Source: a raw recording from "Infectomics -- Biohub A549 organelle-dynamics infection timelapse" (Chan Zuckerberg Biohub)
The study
Live A549 human lung adenocarcinoma cells carrying fluorescent reporters were filmed in 3D on Mantis, a correlative label-free and light-sheet microscope, uninfected or infected with dengue or Zika virus (each MOI 5). With this marker, 81 fields were filmed per condition, one well each; fields of one well can overlap and are not independent replicates.

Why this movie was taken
It is one field of the uninfected control (no virus or vehicle added), for comparison with the infected wells. It was not chosen for what it shows and may be uneventful. Left: fluorescence, green = CAAX-mScarlet (plasma membrane), magenta = H2B-IFP (nucleus). Right: label-free phase of the same field, one plane. 11 frames, 120 min apart, from 5 h to 25 h after the other wells were infected (taking the archive's 'hours post perturbation' as the first frame); 0.260 µm per pixel. The fluorescence is a projection that may not span the cells' whole depth, shown with fixed contrast and gamma 0.7; the brightest parts can saturate. Bleaching, drift and focus are not corrected. No channel reports infection.

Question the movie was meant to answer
How do the membrane, nuclei and overall appearance of uninfected A549 cells behave over these 20 h, as a baseline for the infected wells?

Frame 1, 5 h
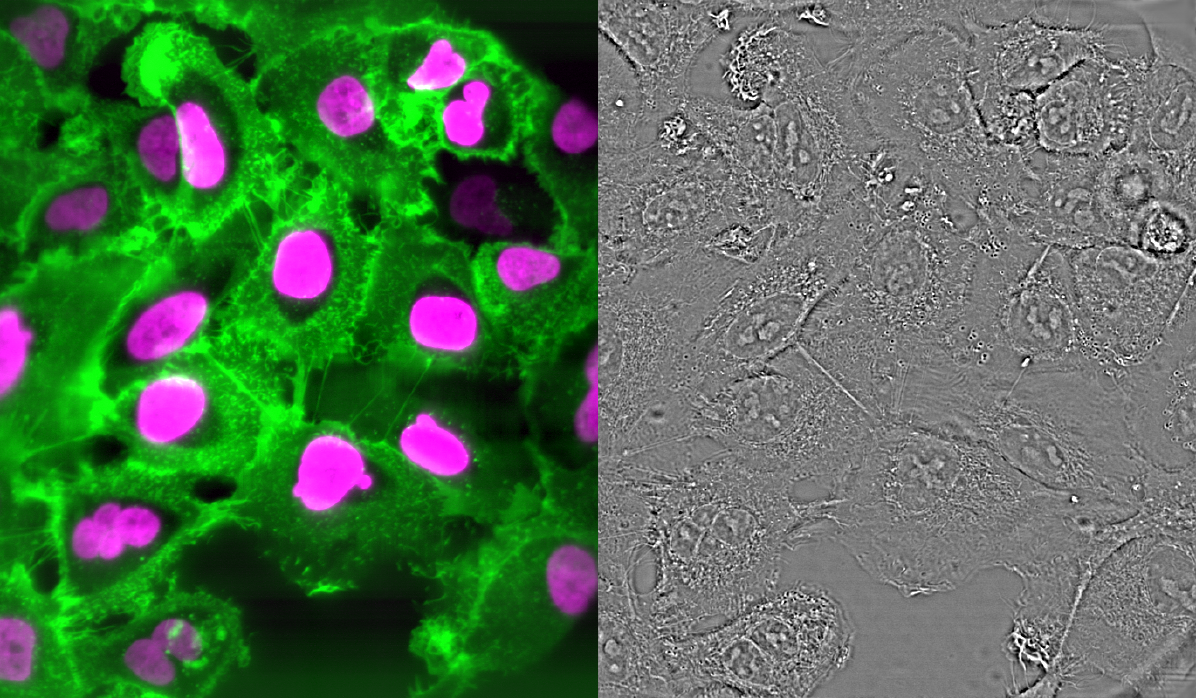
These A549 cells form a loose epithelial sheet of flat, well-attached cells, still short of confluence. CAAX-mScarlet is held in the inner leaflet of the plasma membrane by a lipid tail, so it reports cell edges and protrusions, while H2B-IFP sits in nucleosomes and reports chromatin. Phase, without any label, adds nucleoli and cytoplasmic granules. In culture this line typically doubles in roughly a day, so 20 h could include migration, gap filling and divisions. This uninfected field shows how much change, including any death, occurs without virus.

At 5 h most cells look alive and in interphase: the nuclei have smooth chromatin, phase resolves nucleoli, and no condensed metaphase plate is evident. Short, microvillus-like projections cover many cells, and thin membrane strands cross between neighbours, either retraction fibres or intercellular bridges. Next to the open space, a cell spreads a thin lamella onto bare substrate. Several nuclei are lobed or carry buds, so irregular nuclei exist here without virus, probably reflecting this cancer line's unstable genome. One cell bordering the bare area holds two abutting nuclei, about 10 µm apart centre to centre, with no membrane line between them: probable binucleation. CAAX-rich bodies beside those nuclei are probably internalised membrane. H2B brightness differs widely, most likely through uneven reporter expression, and one cell lacks nearly all CAAX signal although phase shows cell material there. A few compact, granular bodies are probably dying cells or debris.

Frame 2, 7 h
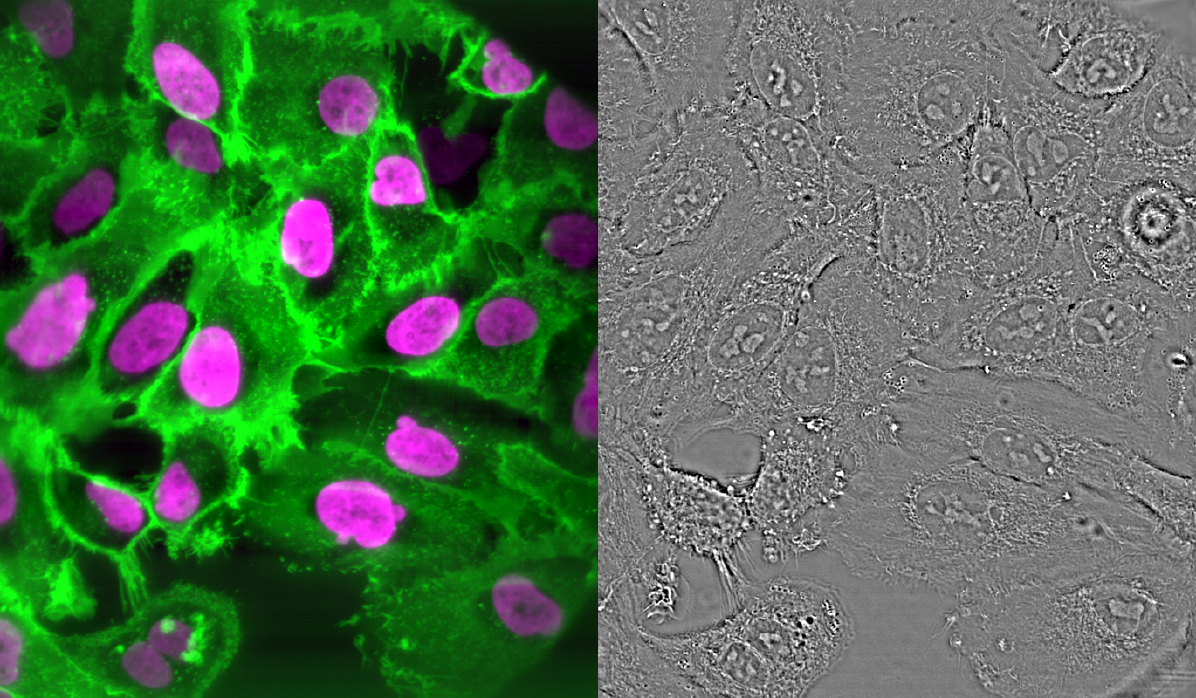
One cell has probably just divided while its neighbours migrate. Where a single cell with a strongly lobed nucleus sat beside the lower gap, two thick, compact cells now share a membrane boundary, and taut fibres anchor them to a neighbour. Their nuclei are small, about 105 µm² each, and phase shows no clear nucleoli, as in newly re-formed nuclei. Each carries roughly half the H2B signal of the lobed nucleus, which strongly favours a division completed between frames, though mitosis itself was missed.

Elsewhere the sheet remodels by migration: most nuclei I can follow shifted roughly 5-15 µm, one about 20 µm, as neighbours slid past one another. One cell at the lower gap extended its lamella a little over 10 µm onto bare substrate, its nucleus following, probably through actin-driven protrusion and adhesion turnover. The bare area shrank only modestly, and a small new gap opened beside the presumed daughters.

Two budded nuclei kept their buds while their cells stayed flat and spread, so budding alone does not signal imminent death. The CAAX-poor cell retains clear nucleoli in phase, favouring low reporter expression over dying. The smooth chromatin noted at 5 h partly reflected saturation; dimmer nuclei now reveal its texture.

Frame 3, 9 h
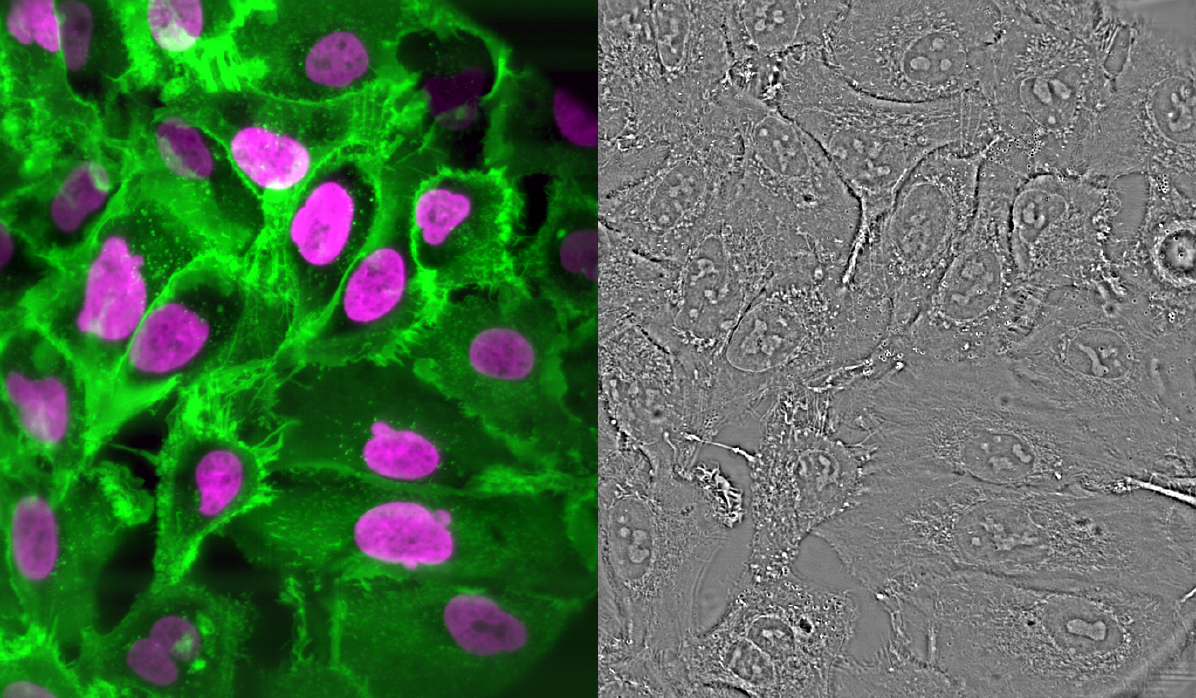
The sheet rearranges faster than before. Cells in the upper and central field move about 10-20 µm past one another, and one cell with a very bright nucleus probably migrated nearly 60 µm, past its neighbours into the upper centre. No other bright nucleus can account for the one that vanished from beside the gap, and the cell trails a tapering tail and parallel CAAX-mScarlet strands back toward that place, most likely retraction fibres left at old adhesions. Its path between the frames was not filmed.

The presumed daughters no longer share a boundary. One probably respread as the elongated cell with the teardrop nucleus, the other perhaps moving to the left margin; the matched nuclei have grown from about 105 µm² to 140-165 µm², as nuclei do while re-forming. The bare area shrinks to about a fifth of its size at 7 h: neighbours advance into it, one nucleus shifting about 12 µm, and the teardrop cell stretches across it and splits it. Respreading after division therefore probably helps close this gap. No mitotic figure is visible.

Budded nuclei persist in cells that stay flat. CAAX puncta stand out near several nuclei, probably endosomes carrying internalised membrane. The ruffled, nucleus-free clump now lies along the edge of a spread cell beside the gap; it could be a folded ruffle of that cell or a remnant lying on it.

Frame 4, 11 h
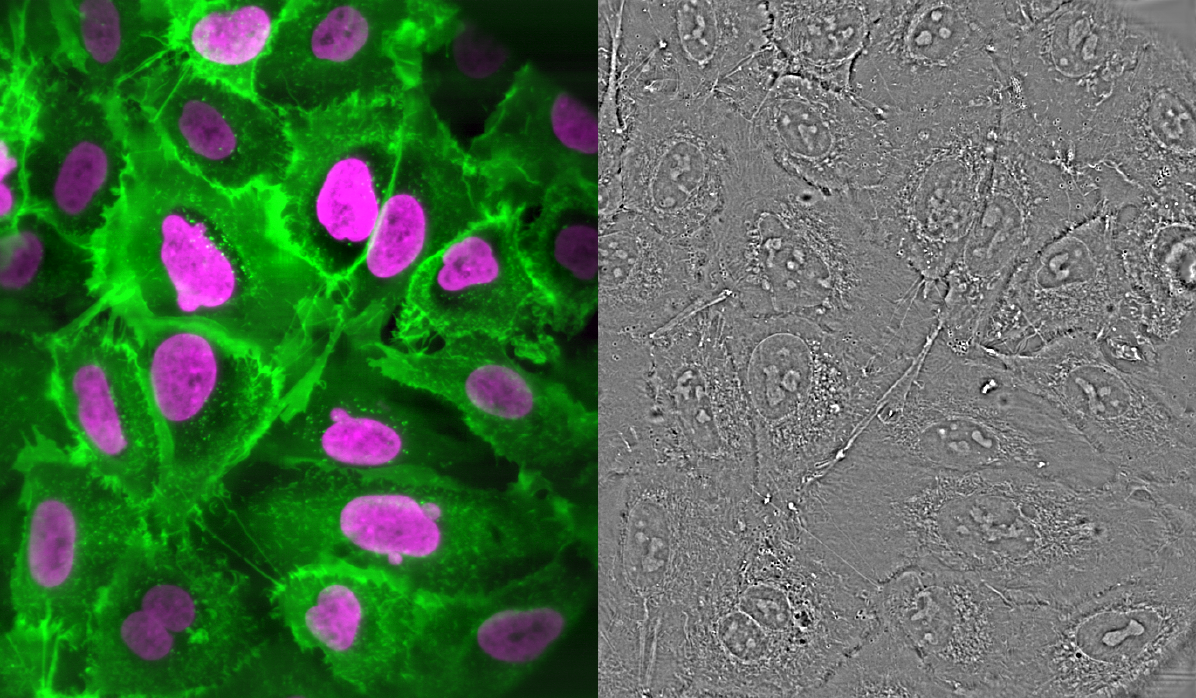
The sheet has closed its lower gap: phase no longer shows the smooth bare substrate there. With no mitotic figure in view in this interval, spreading and migration, including by the probable post-mitotic cell, account for the last of the closure. The cell with the teardrop nucleus probably crossed toward the lower right, about 47 µm if I match it correctly. Fine, straight CAAX-mScarlet strands run from near its former place toward a thick cell with a similar compact nucleus, as retraction fibres would. Another cell could instead have entered from outside, since 2 h sampling misses the path. The bright, fast-moving nucleus from the upper centre has probably continued another 33 µm or so, so single cells can be far more motile than the sheet around them.

The large lobed nucleus travelled about 23 µm as its cell spread into a broad sheet, and CAAX puncta now line one side of the nucleus, suggesting endosomes that repositioned with cell polarity. Its lobes persist. Below, the two abutting nuclei remain in what looks like one cell, now more spread, and phase still shows no membrane between them: probable binucleation, without virus. The ruffled clump has gone from view, detached, flattened, covered or engulfed.

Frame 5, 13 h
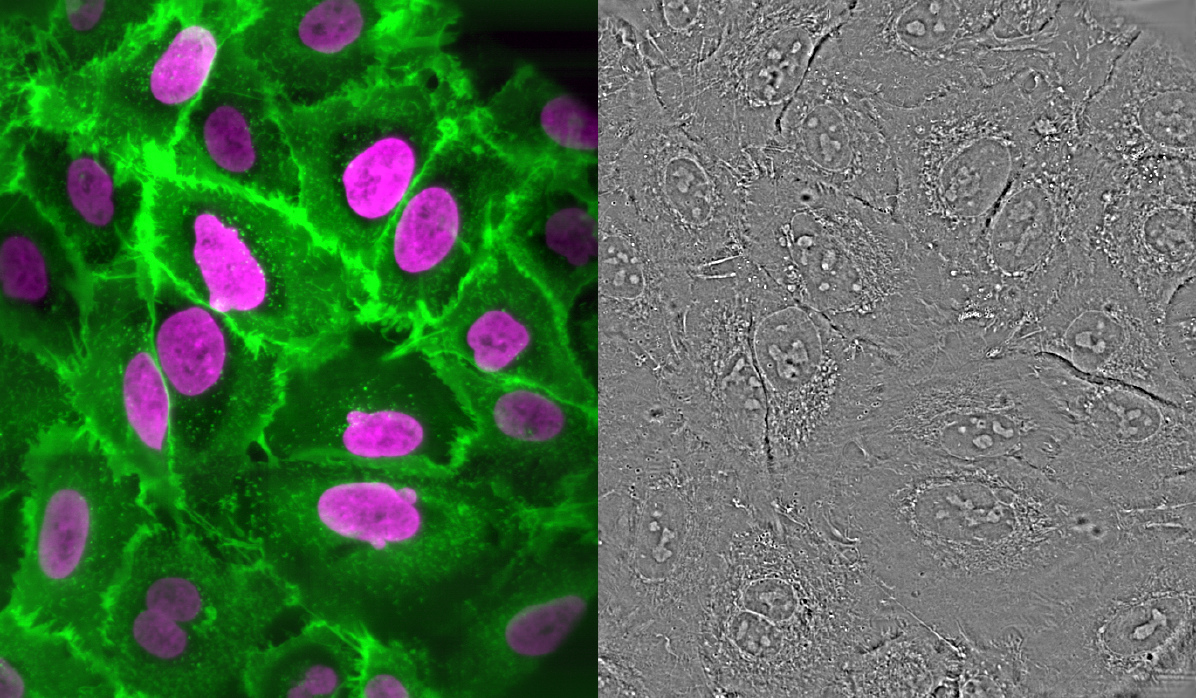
The cells are consolidating contacts while still shifting position. The long, taut strand bundle across the centre is gone, and spiky, CAAX-rich borders now meet there, probably where folded or microvillus-rich membrane stacks at apposed edges; brighter signal alone doesn't show that junctions matured. The bundle may have snapped, retracted or been overgrown.

Two neighbours in the upper centre moved about 8-10 µm together and kept their shared boundary, so adhesion probably coupled them. The bright nucleus of that pair lost its bumpy outline, showing that some irregularity is reversible, probably from changing mechanical load. In the left-centre pair, a nucleus moved roughly 12 µm to press against its neighbour's border and became pointed, suggesting crowding deforms it.

The large lobed nucleus moved about 8 µm toward its CAAX puncta, consistent with the proposed polarity. The two abutting nuclei below moved together, strengthening the case for binucleation. The thick cell near the bottom has probably shifted to the lower margin, though its match is uncertain. I see no mitotic figure or clear new death.

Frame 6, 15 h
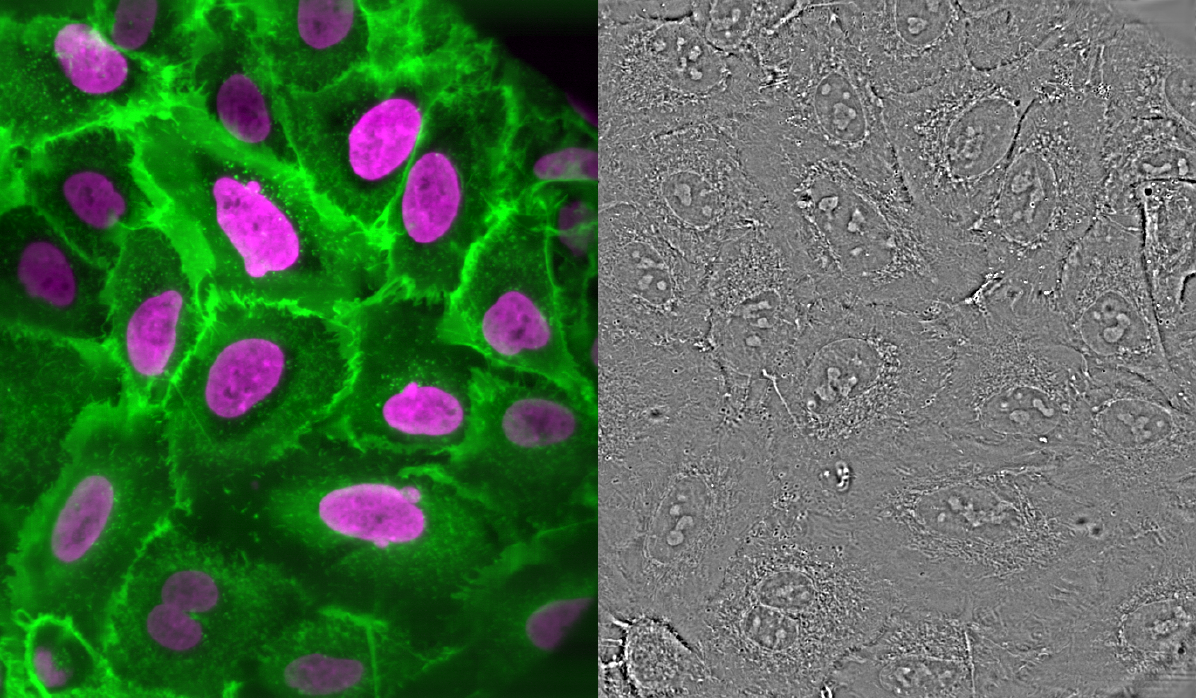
The sheet is still exchanging neighbours. The closely packed left-centre pair separated: the larger oval nucleus shifted about 15 µm one way and the pointed one about 18 µm upward, if size and brightness match them correctly. The oval cell now has a CAAX-rich, fringed border around much of its edge, so contacts are still being remodelled. The other nucleus stays pointed after separation, but at its leading end, which weakens my crowding explanation; cytoskeletal pulling or confinement during migration probably contributes.

The large lobed nucleus moved another 12 µm or so toward its CAAX puncta, further supporting polarity. Broad CAAX-rich bands flank that cell, probably overlapping or folded lamellae. The abutting nuclei below again moved together, strengthening binucleation.

Thick, strongly outlined cells now occupy the lower-left corner and right margin. They may have migrated in, rounded up or begun detaching; the lower-left cell shows no clearly condensed chromatin, so neither mitosis nor death is established.

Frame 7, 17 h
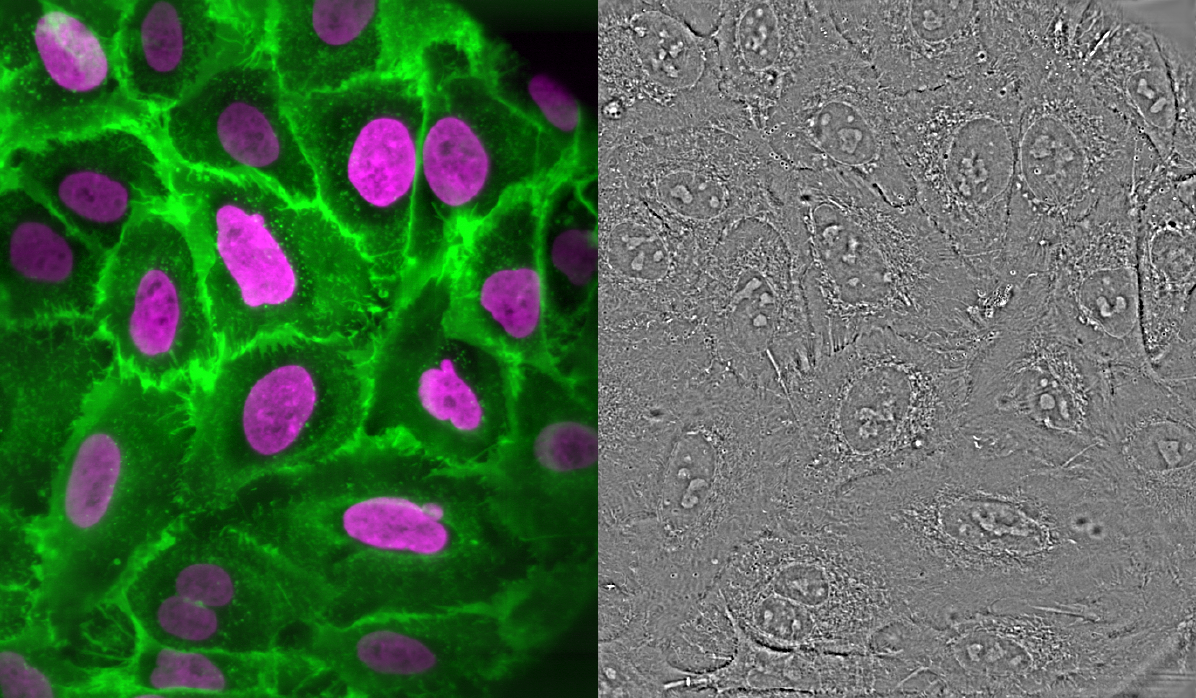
The sheet is still sliding internally without a visible division or new death. The upper-centre pair slid along their shared boundary: one nucleus moved roughly 6 µm downward and its partner about 11 µm up and right, leaving them side by side across a straighter border. They keep contact, but no longer move as a coupled unit.

The large lobed nucleus moved about 8 µm downward, while its CAAX puncta spread along its right side. It no longer follows them, which weakens my claim that they predict direction. The pointed nucleus at left became oval, so that deformation was reversible. Below right, a budded nucleus turned, narrowed and its bud lengthened, probably under cytoskeletal pulling; its cell stays spread, so death is not indicated.

The right-margin cell now shows nucleoli and a less pronounced outline, favouring transient thickening over mitosis or death. The thick lower-left cell probably moved or respread; its match is uncertain. The abutting nuclei remain together.

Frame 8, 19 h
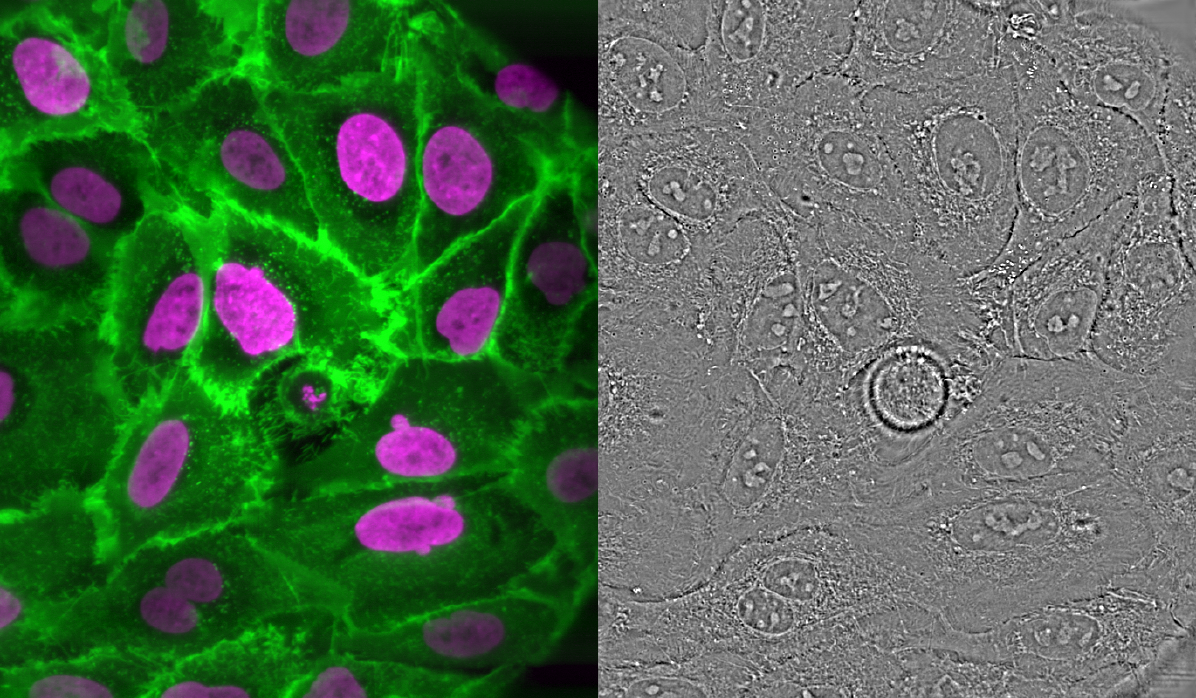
One cell has left its flat interphase state and rounded up, the clearest mitosis candidate so far. The central cell with the large oval nucleus is the likely source: it has become a sphere about 20 µm across, and its roughly 17 by 25 µm nucleus has given way to a small cluster of condensed H2B clumps. Radial CAAX strands cross the zone it vacated, fitting retraction fibres left as adhesions shrink and cortical tension rises. Its smooth outline, without obvious blebs, and clumped chromatin favour prometaphase; rounding with retraction fibres alone would not, because detaching interphase cells do that too (PMC10165398). The clumps carry under a tenth of the H2B signal the flat nucleus had, so the projection probably misses most of this taller cell. Apoptotic fragmentation isn't excluded. Whether daughters appear should decide.

Neighbours are shifting around it: the lobed nucleus moved about 13 µm toward the rounded cell, and its left neighbour's nucleus now presses against their border. Toward the left margin, two nuclei from separate cells have drawn together, from about 21 to 15 µm apart, but a CAAX border still divides them, unlike the abutting nuclei below. The budded nucleus moved about 16 µm and broadened but kept its bud.

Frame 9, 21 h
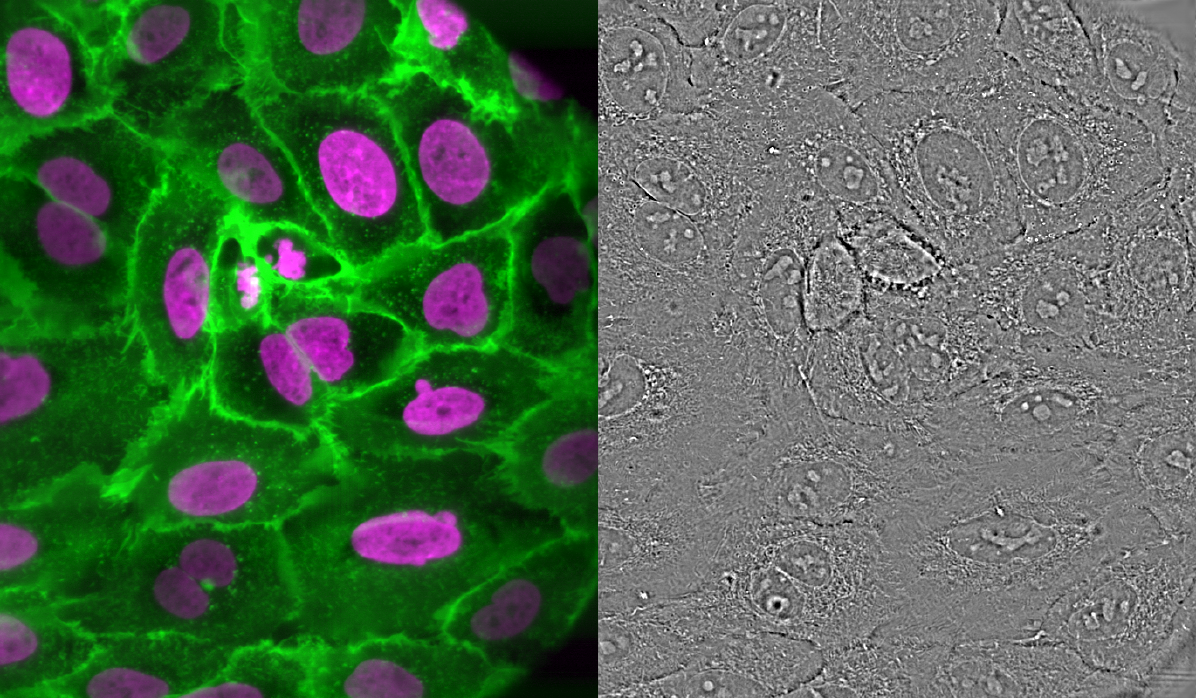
Two divisions probably occurred in the centre within this interval, one behind the other. Where the rounded cell sat, two flat cells now lie side by side with a CAAX-mScarlet border between their nuclei, and phase shows nucleoli: daughters that have rebuilt nuclei and respread. This supports mitosis over apoptosis at 19 h, and the sparse chromatin then was probably incomplete projection. One daughter nucleus is notched, so irregular shape can be present soon after division.

The large, bright lobed nucleus has disappeared. Near its place sit two compact, adjoining cells with dense, clumped H2B and no clear nucleoli, most likely its daughters in telophase. If so, heavy lobing did not prevent mitosis. A small chromatin knob beside one mass could be a lagging chromosome, though this is a guess. Crossed parentage or death of the compact pair isn't excluded, but three central cells becoming five fits two divisions.

Surrounding cells stayed flat and joined. The budded nuclei persist.

